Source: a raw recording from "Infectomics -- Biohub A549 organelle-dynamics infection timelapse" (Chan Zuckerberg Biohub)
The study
Live A549 human lung adenocarcinoma cells carrying fluorescent reporters are imaged in 3D over time on Mantis, a combined label-free and light-sheet microscope. With this marker the archive holds 45 fields of dengue virus infection at MOI 5 (five wells) and 9 uninfected control fields (one well). Fields of one well can overlap, so they are not independent replicates.

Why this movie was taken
It is one field of that collection, infected with dengue virus at MOI 5, and was not chosen for what it shows. Left panel: fluorescence, with green = SEC61B (endoplasmic reticulum) and magenta = pAL40 (viral infection reporter). From general knowledge, not the record, flavivirus sensors of this kind are anchored in the endoplasmic reticulum and move into the nucleus once the viral protease cuts them. Right panel: label-free phase of the same field, one plane. There are 67 frames, 30 min apart, from 3 h to 36 h after infection (taking the archive's 'hours post perturbation' as the first frame), at 0.227 µm per pixel. Fluorescence is a projection that may not span the cells' whole depth, shown with gamma 0.7 and fixed contrast; the brightest parts can saturate. Bleaching, drift and focus are uncorrected.

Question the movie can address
What happens to the endoplasmic reticulum marker, the infection reporter and the cells' shape and number over this period, and does it differ between cells?

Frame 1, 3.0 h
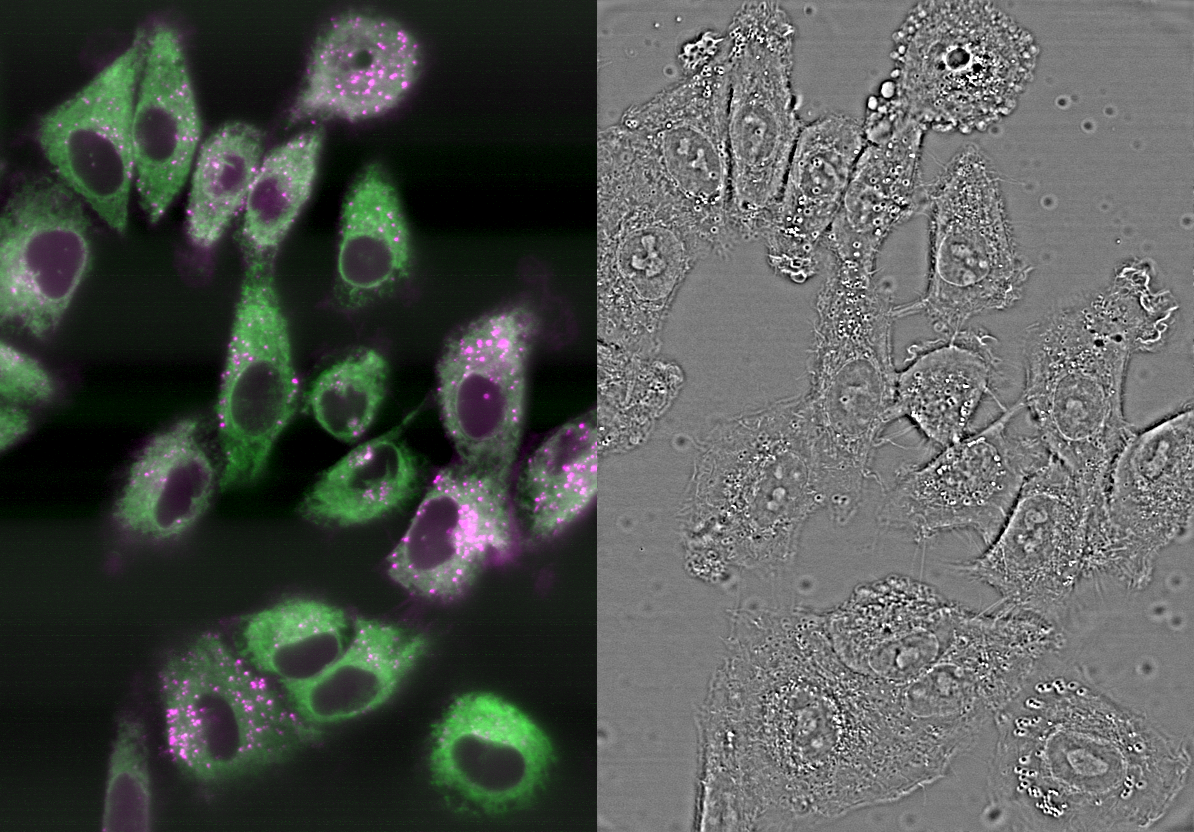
These A549 lung epithelial cells carry SEC61B, a subunit of the translocon through which ribosomes feed new membrane and secretory proteins into the endoplasmic reticulum (ER). Dengue depends on this organelle: from other work, its genome is translated there into one polyprotein, which the viral NS2B-NS3 protease helps cut, and its RNA is copied in pockets of remodelled ER membrane. The pAL40 sensor should therefore stay outside the nucleus until protease appears, then move in, so the movie can ask when each cell becomes infected and what follows.

At 3 h most cells look healthy. They are spread and attached, with visible nucleoli, and SEC61B fills the cytoplasm as a fine network continuous with a sharp nuclear envelope. pAL40 varies widely between cells, probably through uneven expression, and sits as diffuse cytoplasmic haze and bright puncta. The puncta may be lysosomes or sensor aggregates; they do not by themselves report infection. Nuclei hold only weak signal, somewhat higher in strongly expressing cells, which could be uncut sensor leaking in or out-of-focus light. No cell shows clear nuclear accumulation, as expected if little protease has been made. One rounded cell with a blebbed margin and a central vacuole already looks stressed, probably too early to blame on viral replication.

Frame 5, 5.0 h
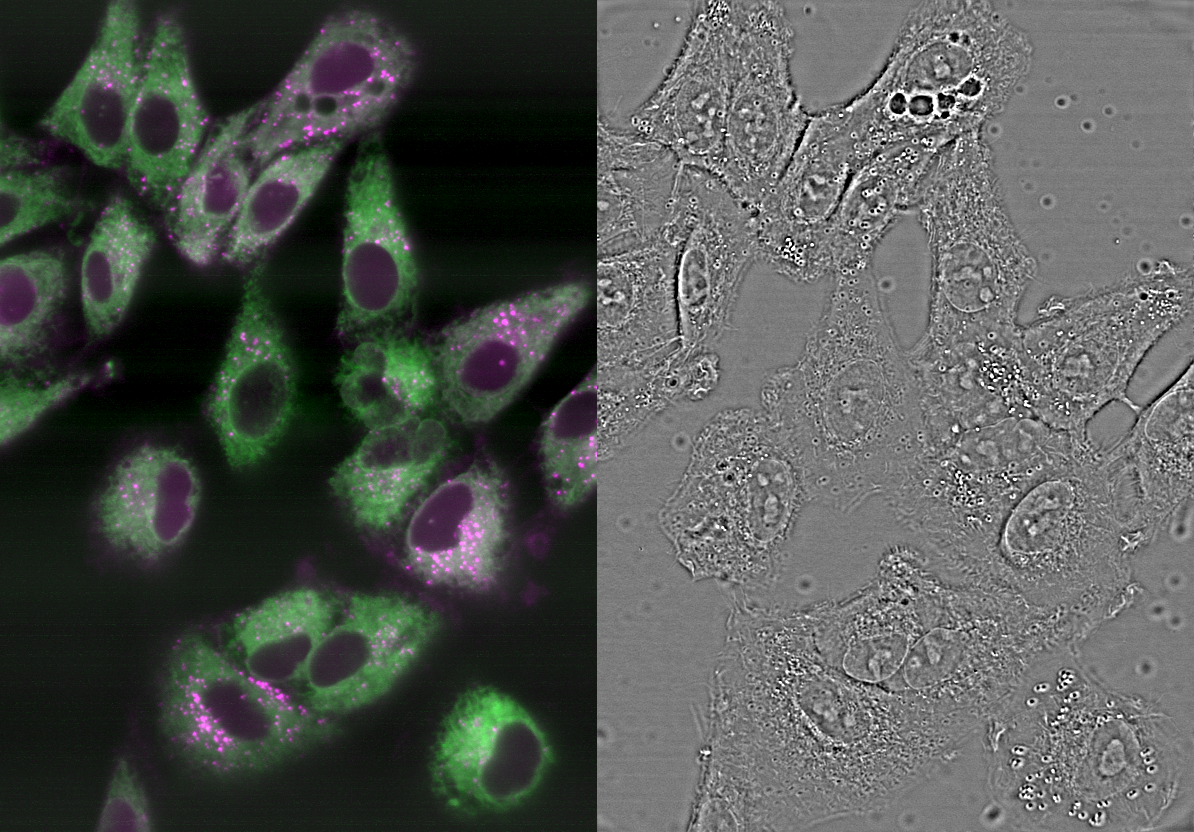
The cells are mainly moving and spreading, with no convincing sign yet of viral protease. pAL40 stays in cytoplasmic haze and puncta; some nuclei look slightly brighter, but none gains signal while its cytoplasm loses it, and differences in depth could explain that. SEC61B remains reticular, with no obvious collapse or clumping of the ER.

The blebbed cell I called stressed flattens from 3.5 h, loses most of its blebs and rejoins its neighbours, so that state was at least partly reversible, although it now carries several large vacuoles that exclude both markers.

Two compact neighbours in the centre also spread. Each nucleus, outlined by SEC61B in its envelope, becomes strikingly lobed by 3.5 h, perhaps with separate micronuclei. They are probably sisters that had just divided, with the envelope resealing around the chromosomes in separate lobes, though the mitosis itself was not seen. The lobes persist to 5 h. That need not mean a faulty division or infection: in an uninfected field of the same experiment, daughters also re-form lobed nuclei, and some are still lobed about two hours later.

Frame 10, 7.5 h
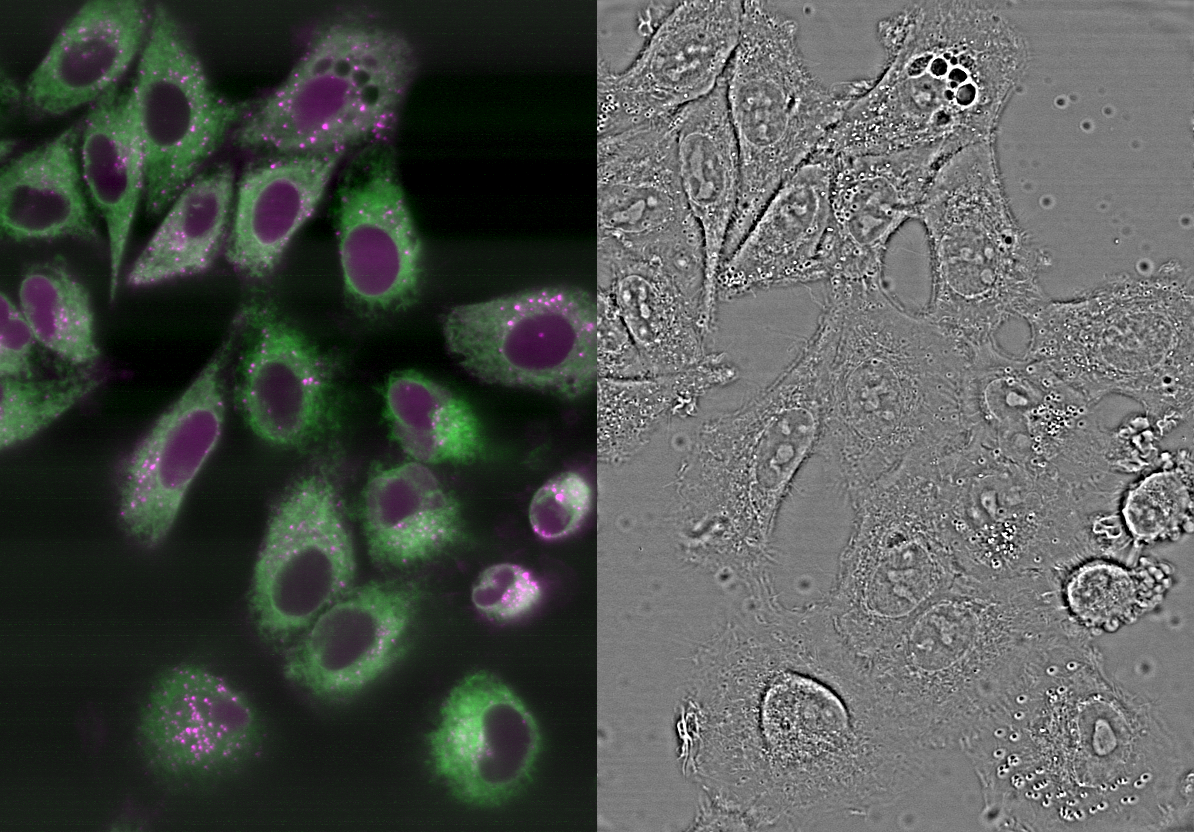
Infected-culture cells are still completing mitosis, so the cell cycle explains the largest changes here. The cell with the brightest pAL40 cytoplasm is flat with an intact nucleus at 6.5 h. By 7 h it has rounded on retraction fibres and lost its SEC61B-outlined nucleus, as expected once the envelope merges into the ER. By 7.5 h it is two blebbing daughters, each with nuclei re-forming as dark zones, so division took about an hour. A cell at the opposite edge of the group rounds at 6.5 h and also yields two cells.

That second pair now has distinct pAL40 in its nuclei. Open mitosis alone is a poor explanation, because the first pair's nuclei exclude the sensor, as do daughters re-forming nuclei in an uninfected field of the same experiment. Some sensor had probably been cut already, an early hint of protease. Elsewhere nuclear signal rises only modestly, with little cytoplasmic loss, and SEC61B stays reticular.

The puncta-rich cell near the bottom thickens at its centre while its margin stays spread, and its nuclear outline blurs. It may be entering mitosis or stressed. The two lobed-nucleus cells survive; their nuclei stay lobed, with pAL40 denser in one main lobe.

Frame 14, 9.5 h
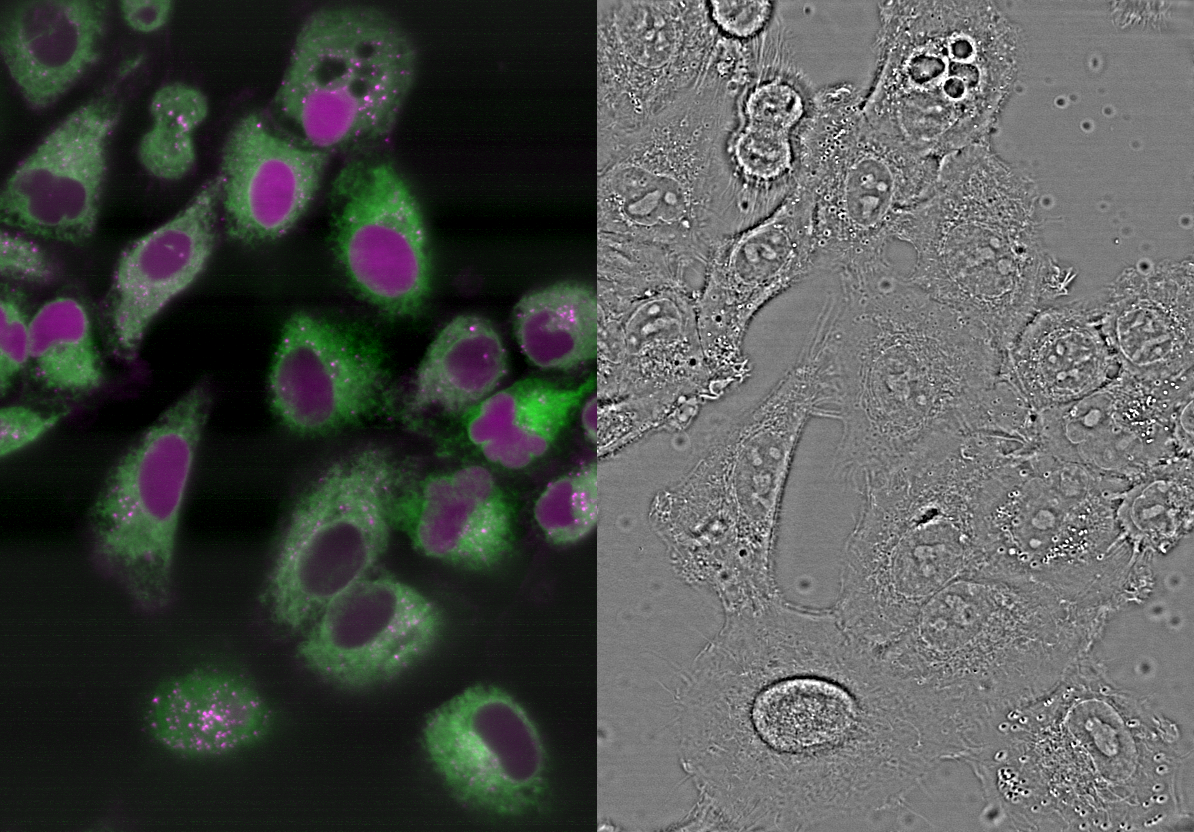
Several cells now probably contain active viral protease, because pAL40 builds up in nuclei that stay intact throughout. The rise is gradual from about 8 to 9.5 h, clearest in the vacuolated cell, its neighbour below and the large oval cell beside them. In the two last, the nucleus-to-cytoplasm ratio climbs from about 0.7 and 1.1 at 7.5 h to 2.1 and 2.7, and haze fades, the pattern expected if cutting frees sensor from the ER. An ER-anchored sensor in other dengue-infected cells also began to enter nuclei at about 8 h (PMC9640912). Other nuclei, such as the lower-right cell's, stay dim, at about half their cytoplasm's level, so cells differ, through infection timing or sensor level.

Division continues alongside. A cell at the right edge rounds by 8.5 h around marker-excluding chromosomes and is two cells by 9 h; their nuclei are only moderately bright at 9.5 h, so mitosis alone need not give strong signal. Another cell is in cytokinesis at 9.5 h.

The lobed nuclei stay plainly lobed while filling with pAL40, so their envelopes still retain it. The puncta-rich cell's SEC61B retracts into its central dome with no visible nucleus; two hours without dividing makes mitosis less likely than stress. Elsewhere the ER stays reticular.

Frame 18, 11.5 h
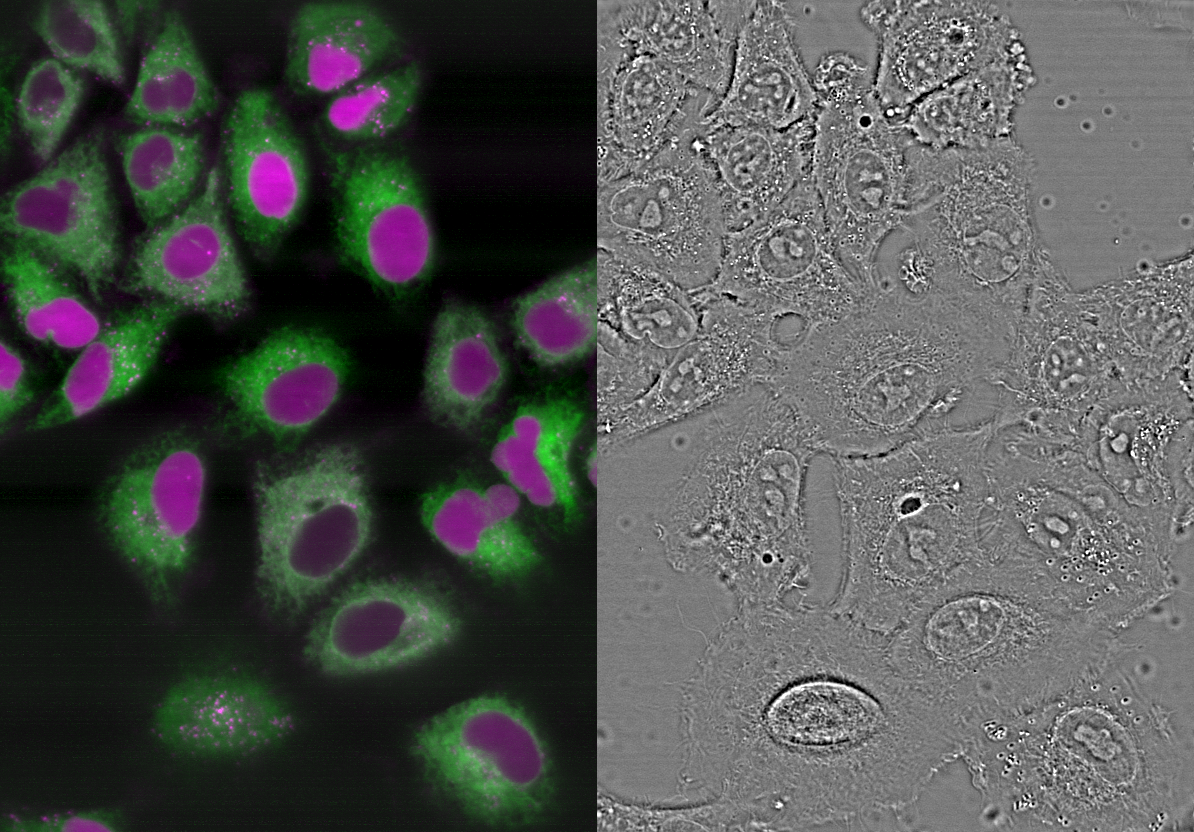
Sensor release now looks convincing in the cell below the vacuolated one: its intact nucleus brightens steadily while its cytoplasm loses pAL40 haze and is left mainly with SEC61B. That reciprocal shift, a rise in nucleus-to-cytoplasm ratio from about 2 to 6 in two hours, fits viral protease cutting the sensor off the ER. The two neighbours near the bottom retain cytoplasmic haze and dim nuclei, with ratios near 0.6, so infection is probably later or absent there.

The vacuolated cell divides despite probable infection. pAL40 floods the cell at 10.5 h as the nucleus disappears, two rounded daughters follow at 11 h, and both have bright nuclei by 11.5 h, probably through rapid re-import of freed sensor. The pair in cytokinesis at 9.5 h instead re-forms dim nuclei, so mitosis alone does not explain the signal. Another cell divides at the upper left.

The puncta-rich cell briefly shows its nucleus at 10–10.5 h, so it was merely hidden earlier. It now looks brighter in pAL40 than the surrounding cytoplasm, whereas at 6.5 h it was a dark zone, so sensor may already be entering. SEC61B remains reticular, without widespread ER collapse.

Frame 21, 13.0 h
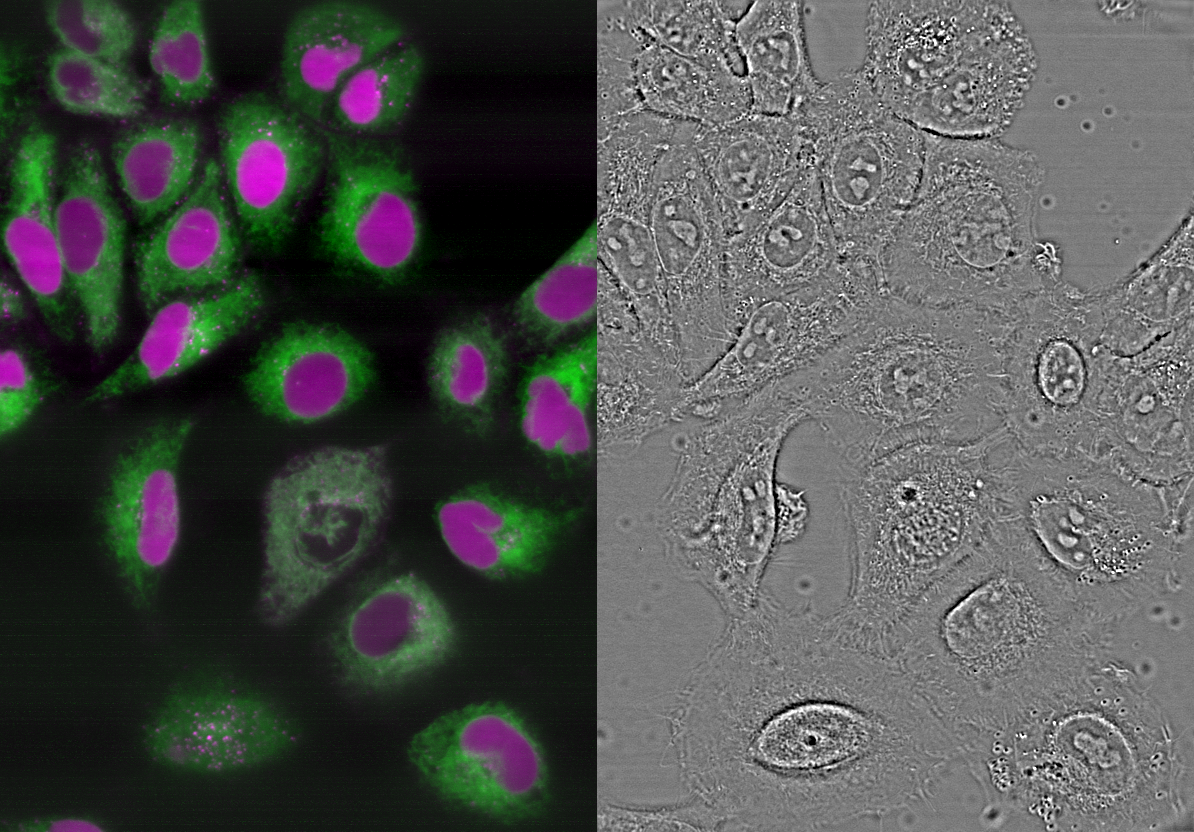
Sensor release is spreading to cells that had lagged. The cell whose nucleus has a bright internal streak, and its neighbour toward the left edge, both had hazy pAL40 cytoplasm at 11.5 h. By 13 h their cytoplasm is mostly SEC61B and their nuclei are somewhat brighter without having broken down. That favours continuing protease cleavage over leakage during mitosis, and the stagger probably reflects differences in viral entry, replication or sensor level.

One of the two late neighbours near the bottom enters mitosis instead. Its nucleus is intact at 12.5 h. At 13 h the envelope outline and nucleoli are gone, and a marker-excluding ring, probably prometaphase chromosomes, surrounds SEC61B-containing membrane. The cell is still spread, and its pAL40 stays cytoplasmic.

The vacuolated cell's probable daughters flatten and keep bright nuclei. The smaller lobe of one lobed nucleus disappears from view by 12.5 h, through rupture, merging or overlap. The ER still shows no general collapse.

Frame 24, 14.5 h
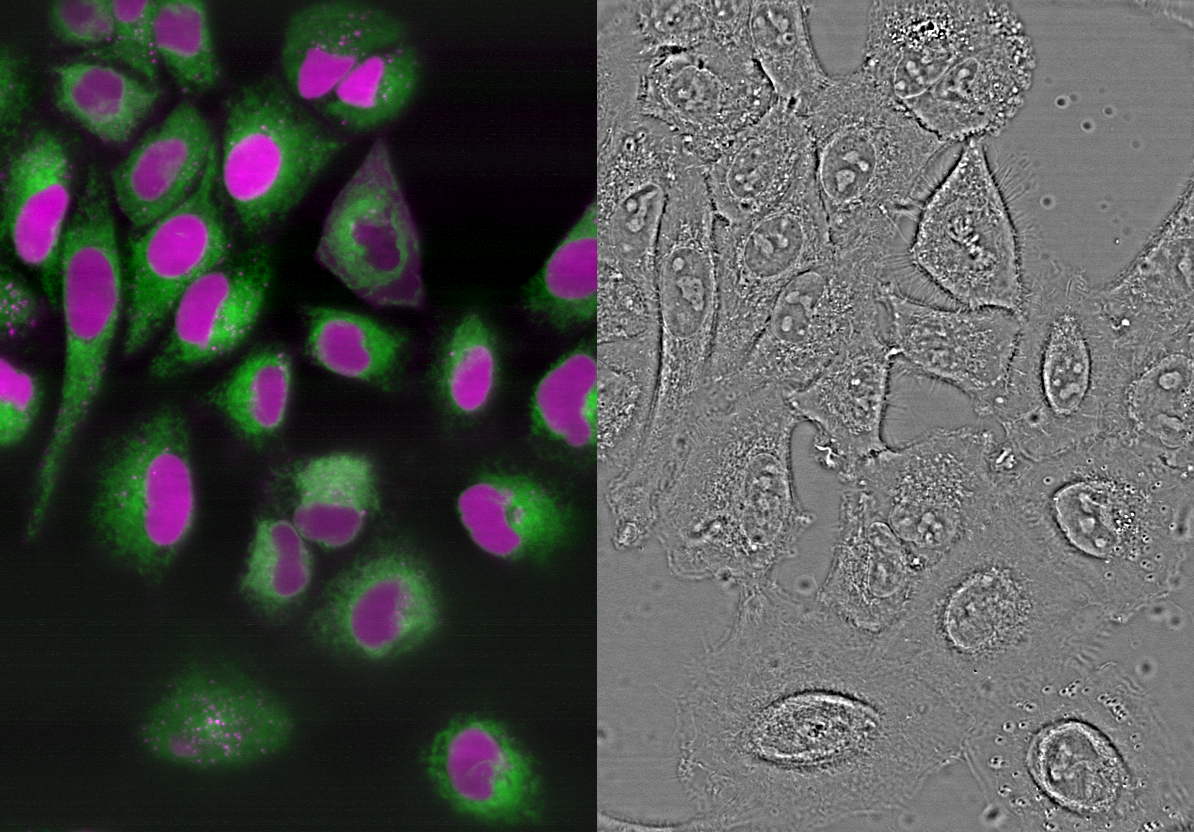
Mitosis now separates cut from uncut sensor. The central cell, whose nucleus already held pAL40, rounds at 14 h with sensor dispersed through it. By 14.5 h it is two spreading daughters with bright nuclei and mainly SEC61B in their cytoplasm, so re-import takes under 30 minutes. The large cell above has now lost its nuclear outline, and its pAL40 fills even corners with little SEC61B. That fits sensor freed from the ER and soluble, probably cut by viral protease before division.

The late neighbour I called prometaphase did divide, by 13.5 h. Its daughters re-form nuclei by 14 h but keep hazy cytoplasm and only moderate nuclear signal, as expected if much sensor remains ER-bound. The undivided late neighbour's intact nucleus brightens gradually while its haze persists, so cleavage may be starting there.

The bottom-right cell's SEC61B territory contracts around a folded nucleus, through stress or approaching mitosis. Elsewhere the ER remains reticular, and infection has not stopped division.

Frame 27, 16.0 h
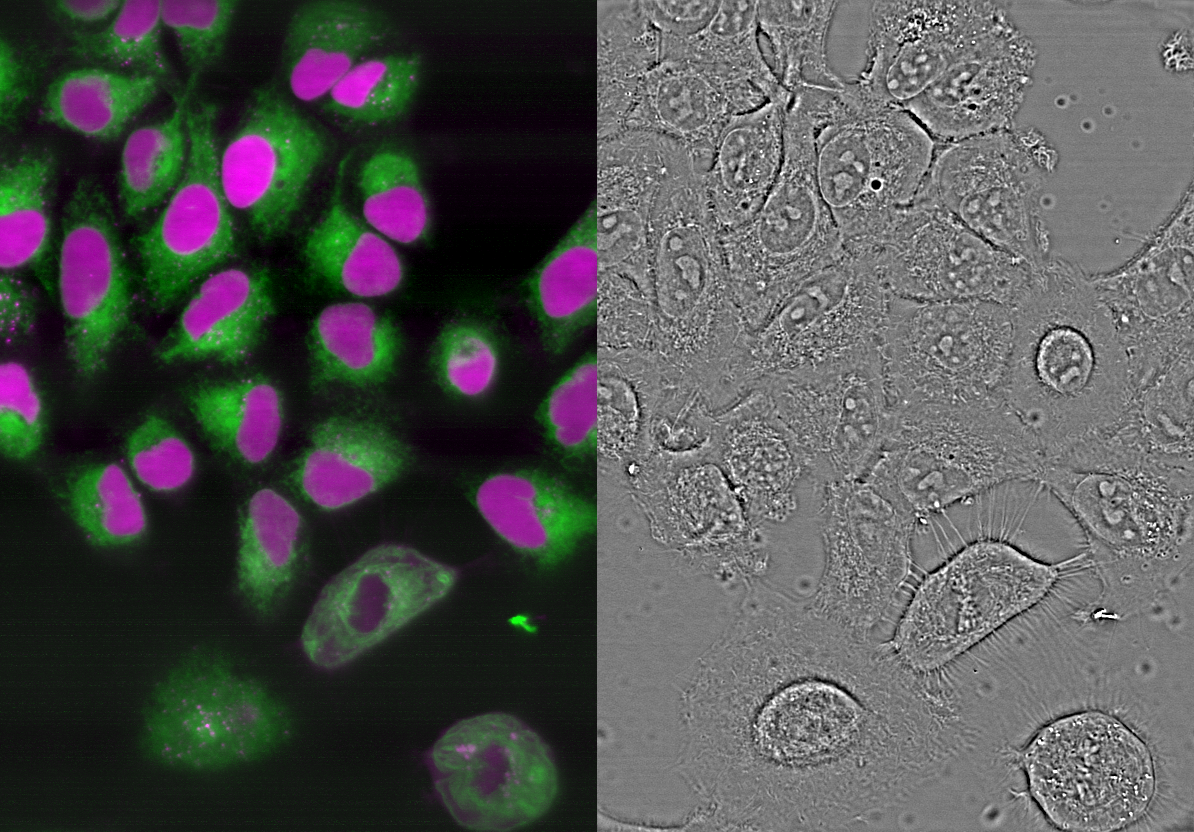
Cells with released sensor keep dividing, and mitosis again shows that much of it is soluble. The large cell I described as lacking a nuclear outline becomes two daughters at 15 h. Their re-forming nuclei already hold pAL40 while some remains in the cytoplasm, and by 15.5 h the cytoplasm is mostly cleared. At the cluster's lower edge, another cell with a pAL40-filled nucleus loses its envelope by 15 h. At 15.5 h it is two blebbing daughters, with sensor in peripheral blebs that contain little SEC61B. Both nuclei are bright by 16 h, consistent with rapid import of protease-cut sensor.

The undivided late neighbour and the bottom-right cell have entered mitosis by 16 h, with dark chromosome zones surrounded by SEC61B membrane. The bottom-right cell's earlier contraction was therefore probably preparation for division. The late neighbour's earlier daughters gain nuclear signal and lose some haze, suggesting continuing cleavage. The right-hand compact cell rounds further, through stress or approaching mitosis. Interphase ER remains largely reticular, but SEC61B begins to favour one side of many nuclei: its densest perinuclear sector is now about 1.8–1.9 times the median, up from about 1.6 until 14 h.

